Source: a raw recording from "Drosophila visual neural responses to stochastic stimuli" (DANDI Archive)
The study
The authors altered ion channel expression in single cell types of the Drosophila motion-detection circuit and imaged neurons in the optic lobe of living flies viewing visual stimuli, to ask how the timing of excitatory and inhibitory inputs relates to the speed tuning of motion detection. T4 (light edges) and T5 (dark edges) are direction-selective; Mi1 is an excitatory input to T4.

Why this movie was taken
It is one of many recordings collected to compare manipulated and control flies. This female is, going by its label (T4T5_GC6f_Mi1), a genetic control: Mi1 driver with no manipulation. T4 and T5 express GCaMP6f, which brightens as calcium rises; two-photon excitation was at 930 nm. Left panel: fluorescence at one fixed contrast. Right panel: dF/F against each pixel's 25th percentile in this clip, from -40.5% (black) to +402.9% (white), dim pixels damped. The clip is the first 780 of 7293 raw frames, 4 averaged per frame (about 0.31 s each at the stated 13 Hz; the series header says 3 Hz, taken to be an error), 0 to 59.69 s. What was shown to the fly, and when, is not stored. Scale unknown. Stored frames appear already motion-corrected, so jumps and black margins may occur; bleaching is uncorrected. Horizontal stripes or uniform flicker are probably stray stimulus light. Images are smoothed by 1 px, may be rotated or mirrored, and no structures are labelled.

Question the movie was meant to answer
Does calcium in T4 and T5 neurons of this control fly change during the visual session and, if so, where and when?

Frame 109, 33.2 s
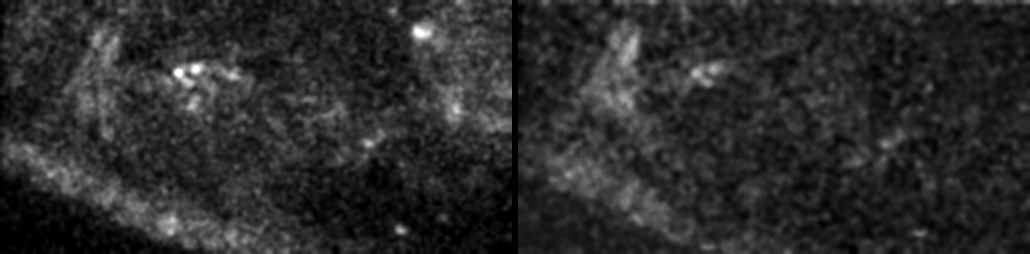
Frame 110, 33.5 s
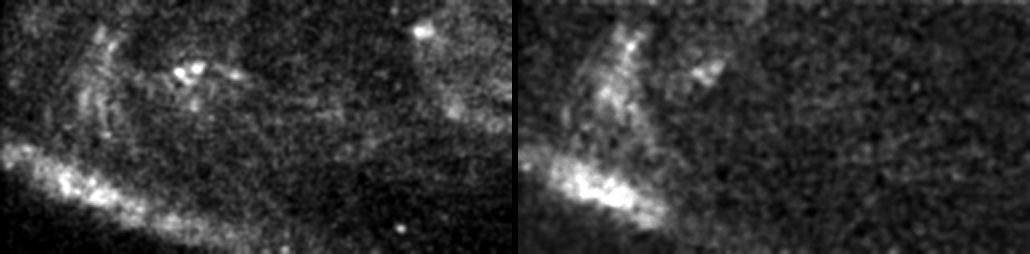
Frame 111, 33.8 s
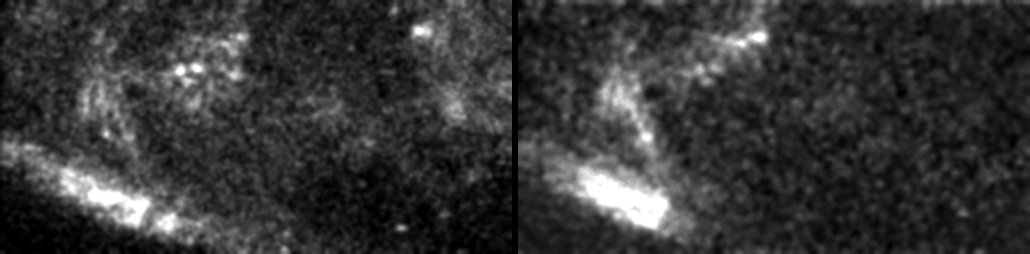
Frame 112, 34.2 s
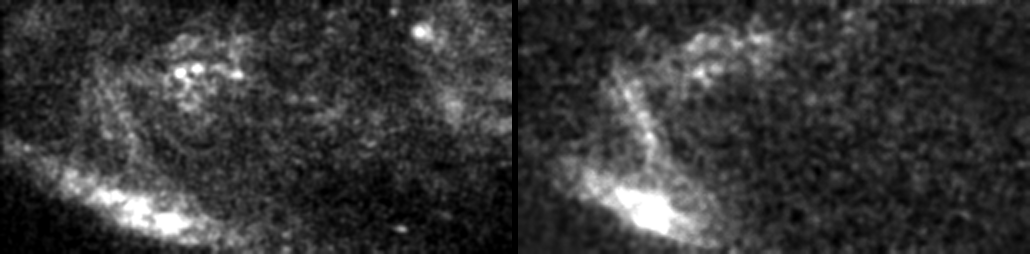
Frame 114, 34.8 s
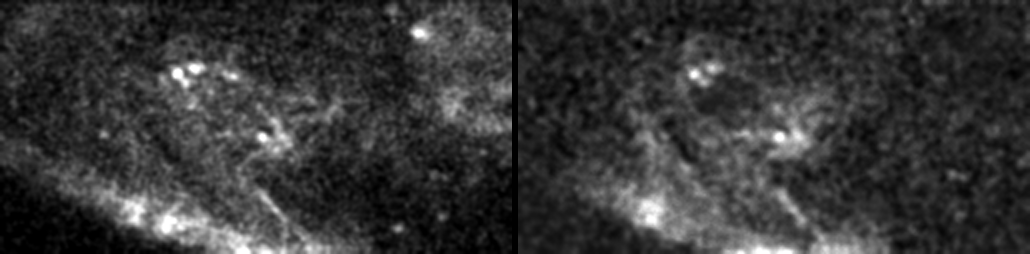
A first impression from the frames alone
Passing activity outlines nested hooked paths that could be whole columnar cells. Seen: at 33.8-34.2 s an active margin stretch, a beaded strand reaching almost to it and a beaded neurite continuing toward the cluster are bright together and form a hook. At 34.8 s a straight fibre from the landmark end of the margin and a deep spot form a second path inside the first. Known: T4 cells have medulla dendrites and an axon to the lobula plate, with column order kept. Inference: the sweep may be tracing T4-like dendrite, axon and terminal column by column, giving a functional anatomy without sparse labelling. Continuity is not resolved.

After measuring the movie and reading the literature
Passing motion lights up nested fibre paths
As a visual stimulus swept past a living fly, motion-sensing nerve cells lit up in order, so that stretches of edge tissue, fibres and deeper spots in matching positions brightened almost together and drew two nested hooks, although neither unbroken paths nor single whole cells could be shown.

T4 and T5 cells have dendrites in M10 or Lo1 and send fibres through the second optic chiasm to the lobula plate in retinotopic order. The first reader saw nested hooks light up as activity passed along the margin, and suggested whole columnar cells were being traced.

What cannot be claimed comes first. No sparse label or stimulus record exists here, so cell identity is untested. The outer hook is complete in 1 of 2 full sweeps, and between fan and cluster it fades to flank level. When local haze is subtracted, 9 of 16 places, including fan, upper strand and neurite, lose a reliable match to the margin. Outside the sweeps the inner path does not keep its preferred position.

What is seen: in frames 110-112 margin, fan, strand and neurite are bright together; in frame 114 straight fibre and deep spot are, the latter in 2 of 2 sweeps. Motion is under a pixel. An earlier sweep runs the other way along the margin, and the order of peaks reverses, rho -0.78 over 79 blocks. Seven of 16 places keep their match to the margin in both sweeps after haze subtraction: lower and middle strand, straight fibre and two deep spots clearly, two cluster spots marginally. With the smooth gradient removed, map agreement is modest (0.38, p=0.02). Fibre paths with deep spots are active in 3 of 5 other flies, all with reversed order, one weakly; the other two are uninformative.

The likeliest reading is a position map shared by many cells. Neighbouring deep targets prefer opposite sweeps (3.19 vs 1.36; 0.59 vs 2.48), whereas one T4 or T5 cell has one preferred direction; contrast polarity may differ between sweeps. The cluster leads its best-matched margin by 0.46 s in both sweeps, unlike a simple relay. Straight fibre and deep spot share residual activity, 0.46, the best hint of common cells. Axons and cell-body fibres cannot be separated.

Processing: averaging four raw frames into 0.31 s can make successive activity look simultaneous and join neighbouring columns into one hook; smoothing and the dF/F baseline can widen strands. None of these would reverse the order between sweeps. The excerpt holds only two full sweeps.

The nearest paper opened, PMC6797552, gives this course from EM; PMC8769539 maps terminals by imaging. Left as new is the live view of margin, fibres and spots in one position order, at bundle level. The source paper could not be opened.

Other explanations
1) The hook is one whole T4 cell (strongest form of the first reading): about 0.05. For: beaded strand, position match, straight fibre and deepA keep residual correlation 0.46 after the margin signal is regressed out (all other pairs -0.26 to 0.35), so this inner pair may share cells. Against: gap at fan top, opposite preferences among targets, strand-cluster residual only 0.08-0.16, dense labelling.
2) Different cells sharing visual position (for example T5 margin with T4 fibres): not excluded, compatible with the best explanation; 0.4 for at least part of the path. The cluster leads its best-correlated margin by 1.5 frames, 0.46 s, in 2 of 2 sweeps (40.3 vs 41.8; 111.8 vs 113.4) and is already high at frame 108, so it is not a simple relay from that margin.
3) Fibres are partly cell-body fibres: both these and the axon of T4 cross the chiasm. Not separable; 0.35.
4) Out-of-focus margin haze makes the upper fan and neurite correlations: 0.3 for correlations there, given a check, but not for lower strand, straight fibre and deep spots.
5) Motion or stimulus light makes the whole pattern: below 0.03 (order reverses, shift under 1 px).

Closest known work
Nearest opened: PMC6797552 (passages), EM of the second optic chiasm. T4 runs from its cell body in the lobula plate cortex through the chiasm to M10, turns 180 degrees and returns to a lobula plate layer; T5 turns at Lo1; retinotopy is kept. Same: course and order. Different: fixed tissue, no activity. Left as new: seeing that order live, in fibres and deep spots at once, in two opposite sweeps.
PMC8769539 (opened, passages): GCaMP6f in T4/T5 terminals, moving edges, receptive-field centres and topographic tuning maps. Passages read concern terminals, not dendrite layer and fibres together.
PMC5582866 (opened, passages): T4/T5 imaging in the lobula plate, columnar organisation, one preferred direction per subtype; no dendrite-fibre-terminal tracing in passages read.
PMC5047565 (opened, passages): response maps of T4/T5 terminals to gratings.
PMC12724164 (not opened, abstract only): T4/T5 dendrite morphology from EM.

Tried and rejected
Motion artefact. Distant-margin correlation as refuter: not met for strand and cluster before haze subtraction, met or undecided for the fan, upper strand, neurite and cluster right edge after it. Residual correlation linking strand and cluster: 0.08-0.16, but adjacent strand pieces, the positive control, give only 0.26-0.35, so the test has little power. Gradient-removed map: p=0.02, modest. Dendrite-to-terminal latency: frames too coarse, and the cluster leads. Other4 and other6 as negatives: uninformative. Not run: raw-rate timing (only 4-frame averages available), sparse-label or connectome comparison, the full 7293-frame recording.

